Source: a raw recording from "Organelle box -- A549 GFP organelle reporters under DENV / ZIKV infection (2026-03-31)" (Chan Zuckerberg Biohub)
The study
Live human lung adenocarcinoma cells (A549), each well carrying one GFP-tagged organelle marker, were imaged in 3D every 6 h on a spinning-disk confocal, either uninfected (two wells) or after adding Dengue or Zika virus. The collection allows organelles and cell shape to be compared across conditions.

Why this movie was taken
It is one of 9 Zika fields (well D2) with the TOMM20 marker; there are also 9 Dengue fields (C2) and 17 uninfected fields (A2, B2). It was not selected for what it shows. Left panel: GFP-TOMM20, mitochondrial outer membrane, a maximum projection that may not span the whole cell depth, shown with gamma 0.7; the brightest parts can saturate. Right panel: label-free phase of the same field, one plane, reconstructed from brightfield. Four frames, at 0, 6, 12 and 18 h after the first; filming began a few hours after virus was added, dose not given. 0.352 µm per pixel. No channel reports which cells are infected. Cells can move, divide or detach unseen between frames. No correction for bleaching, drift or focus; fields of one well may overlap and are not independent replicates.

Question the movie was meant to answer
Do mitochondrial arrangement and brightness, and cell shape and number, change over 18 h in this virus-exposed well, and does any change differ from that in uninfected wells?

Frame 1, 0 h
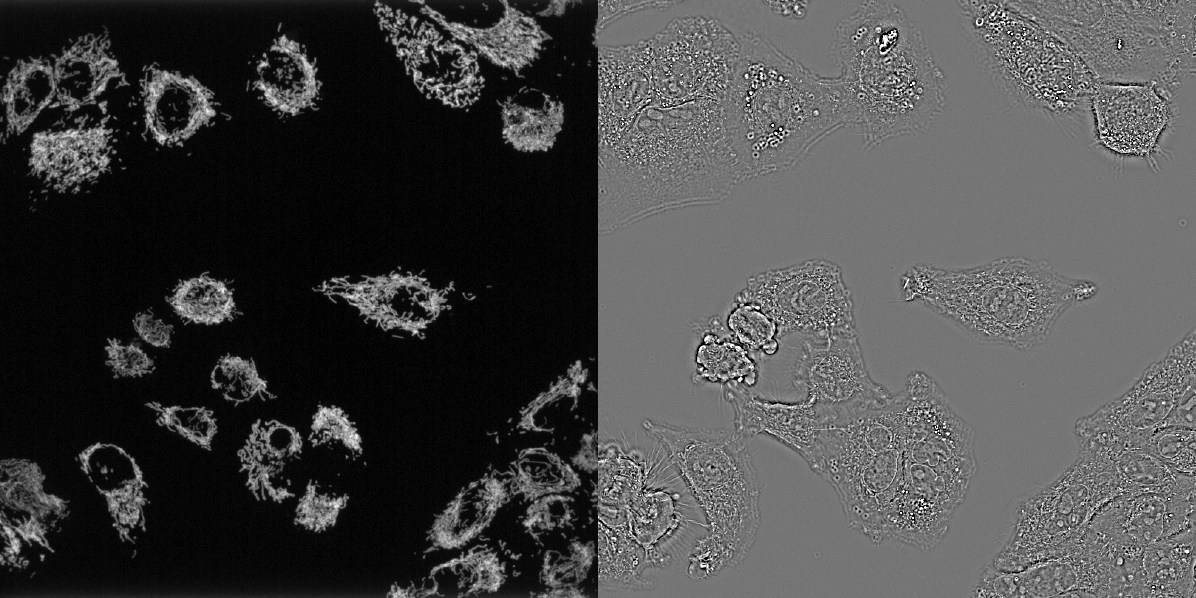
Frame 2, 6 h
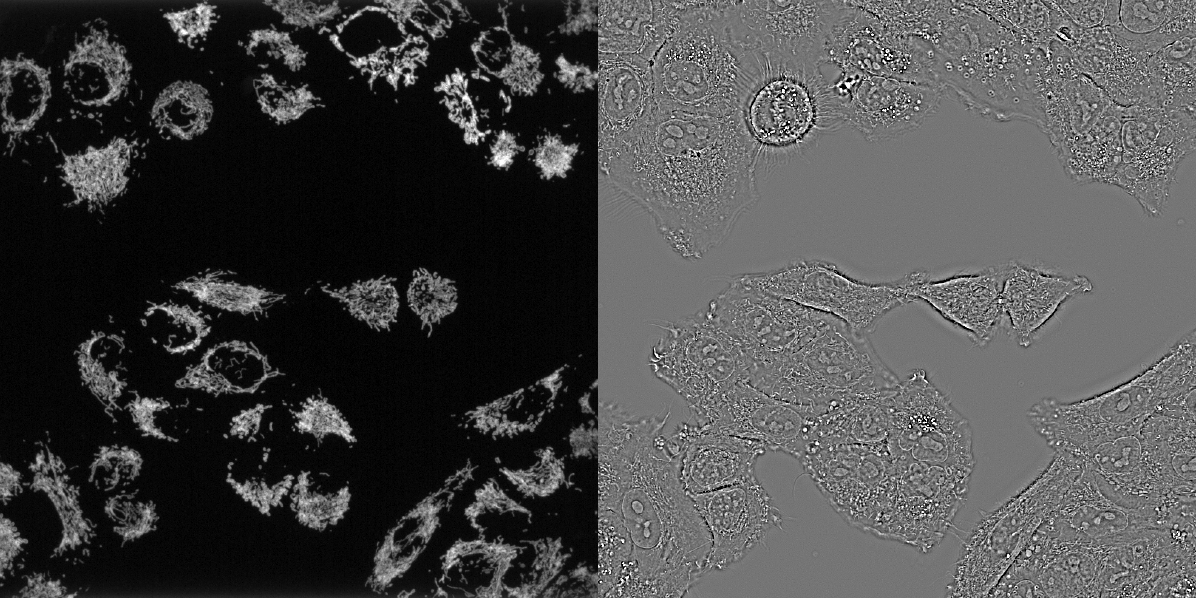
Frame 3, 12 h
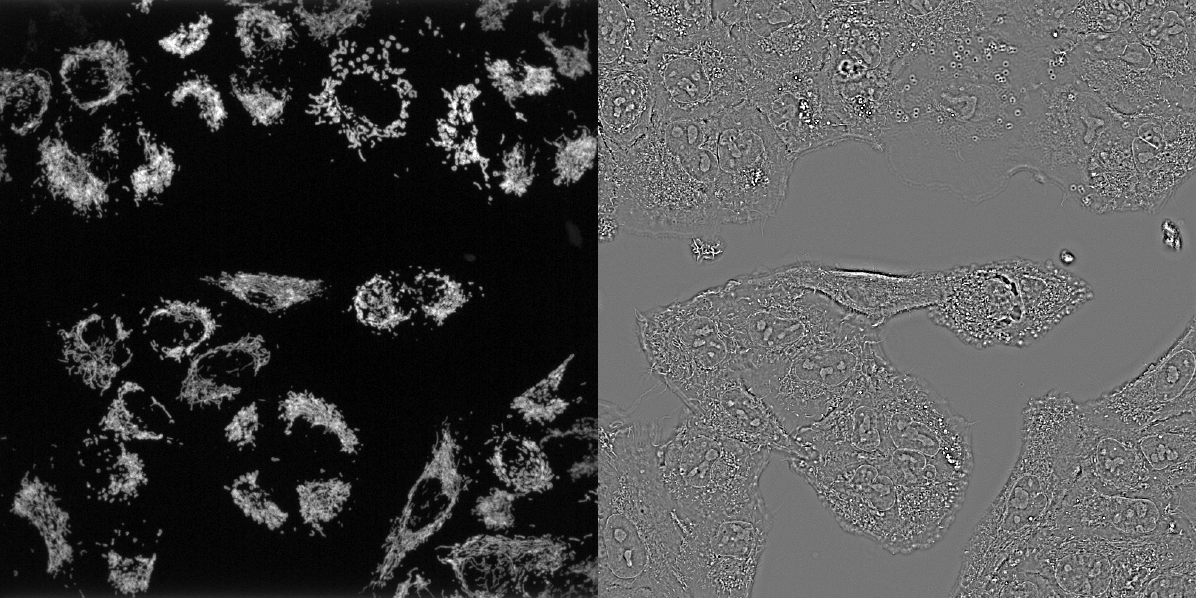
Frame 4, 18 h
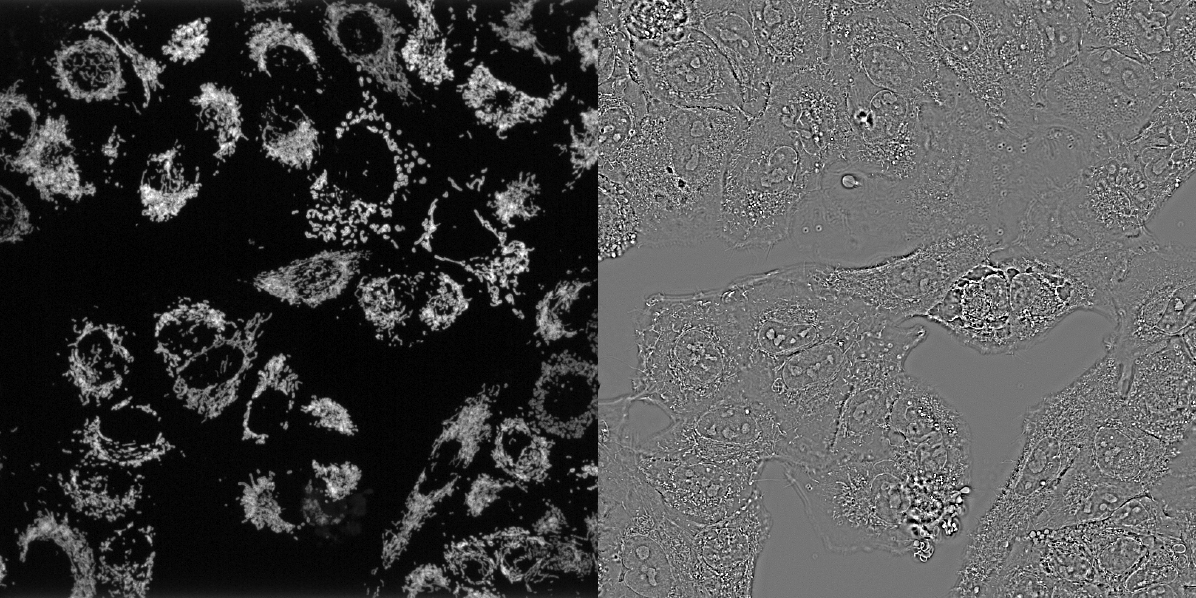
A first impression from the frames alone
The sister pair may be a failed or reversed cytokinesis that made one binucleate cell. At 6 h two compact mitochondrial networks sit in cell bodies that meet only at a narrow bridge with gaps beside it. At 12 h the phase image shows one spindle-shaped outline holding both networks, with no clear border between the former halves. At 18 h both networks still lie side by side in one lens-shaped body. The notes treat them as two sisters under a shared stress. A shared cytoplasm would also explain why both networks shorten together and why compartments border both nuclei. Uninfected A549 cells can become binucleate too, and overlapping or tightly apposed sisters could hide a border, so this is a hypothesis.

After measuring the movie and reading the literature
Sister cells look merged, but a line remains
Two cells that had just divided in a Zika-exposed well come to share one outline, but at 12 h a line still runs between them over most of the contact, and pairs in uninfected wells share outlines too, so they are more likely two cells pressed together than one cell with two nuclei.

No test available here can prove or exclude a membrane between these two cells: the files hold one phase plane and a mitochondrial projection. The claim concerns one pair.

Seen: a single cell divides between 0 and 6 h. At 6 h its halves meet only at a thin neck with a midbody-like spot, so furrowing was almost complete. By 12 h they share a spindle-shaped outline, and at 18 h a lens-shaped one. The first reader's geometry is right.

The statement that no clear border remains fails at 12 h. A smooth line passes between the nuclei and bends round the left nucleus and its dark compartments. It scores 0.62, above all 300 random traces through cells in that frame (median 0.29), but fades near the lower edge. At 18 h a slit remains between the nuclei, yet it scores no better than the space between nuclei of a probable binucleate cell (96th and 95th percentiles). So 12 h speaks for two cells and 18 h is undecided. That the line is plasma membrane is inferred. Some mitochondria also cross the gap in projection at 12 h, which speaks mildly for shared cytoplasm, or for overlap.

The look of the pair is ordinary. Two nuclei with two networks in one smooth outline occur in both uninfected fields and one other Zika field, 3 of 5 movies opened. In the uninfected2_5 unit the border score climbs from the 23rd to the 92nd percentile over 18 h, which suggests that phase can hide a border for hours. One dividing pair in that field became two ordinary-looking cells.

The supporting arguments are weak. Near-equal mitochondrial brightness was present at 6 h, as expected of sisters. The corridor between networks failed its binucleate control.

I favour two apposed daughters, perhaps with a late bridge (about 70%), over one binucleate cell (about 25%). Cause is untested: no channel reports infection, and no rate of failed division was measured in any well.

The record has no paper. The nearest opened work reports mitotic errors in Zika-infected neural progenitors (PMC5180086). My searches found no Zika report of cytokinesis failure, but this movie does not supply one. Dark compartments beside nuclei recur in ZIKV_6 at 18 h and resemble vacuolation already described for Zika (PMC7508361); their identity was not tested. The archive's 3D stack could settle the border.

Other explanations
1. Reversed cytokinesis or failed abscission, one binucleate cell: about 25%. For: shared outline at 12 and 18 h, no border traced edge to edge, mitochondria bridging the gap in projection at 12 h, near-equal brightness. Against: the strong 12 h line and one-sided compartments. Equal brightness was already present at 6 h, so it does not favour this.
2. Fusion of the sisters, or one lying over the other: together about 5%. Nothing seen requires fusion; the nuclei lie side by side rather than stacked.
3. Display artefact: very unlikely for the shape change, which is large and in both panels. But the single phase plane can hide a border, and the mitochondrial maximum projection can make separate networks seem to touch.

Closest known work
Nearest opened: PMC5180086 (keyword passages). Live imaging of Zika-infected neural progenitors shows multipolar spindles, lagging chromosomes, micronuclei and death of progeny. Same virus and live division; different cells, and binucleation or cytokinesis failure did not appear in the passages returned. What would be new is failed cytokinesis in A549 under Zika, which this movie does not establish.
PMC5303270 (opened): extra centriolar foci and spindle mispositioning; keyword search found no binucle-, multinucle-, cytokinesis or A549.
PMC7508361 (keyword passages): paraptosis-like vacuolation in Zika-infected muscle cells, citing Monel 2017; bears on the dark compartments only.
PMC7381349 (keyword passages): mitochondrial fragmentation in Zika-infected RPE cells, fixed at 48 h.
PMC11496782 (keyword passages): label-free phase imaging of Japanese encephalitis virus-infected Vero cells; nothing on binucleation seen in the passages read.
PMC4936369 (abstract only): Salmonella blocks host cytokinesis and causes binucleation. PMC5355243 and PMC4910772 (abstracts only): binucleation under asbestos or nanotubes, live imaging.

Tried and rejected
Mitochondria-free corridor as a test of a barrier: rejected. A five-nucleus cell in ZIKV_0 gave 0.17, but a probable binucleate cell in ZIKV_6 gave 0.006, like separate cells.
First path trace at 12 h went round the pair; its left/right split was discarded.
Ridge score: separates the 12 h line from random traces but does not say which membrane it is. The ZIKV_6 binucleate control reached the 95th percentile, a side-by-side uninfected unit (uninfected1_8, 6 h) the 96th, and the ZIKV_0 pair at 12 h the 85th.
Brightness equality: rejected, since sisters match at 6 h.
Not run: counts of two-network, one-outline units per well, because colony borders are often invisible in phase; 3D membrane search, because the files hold one plane.

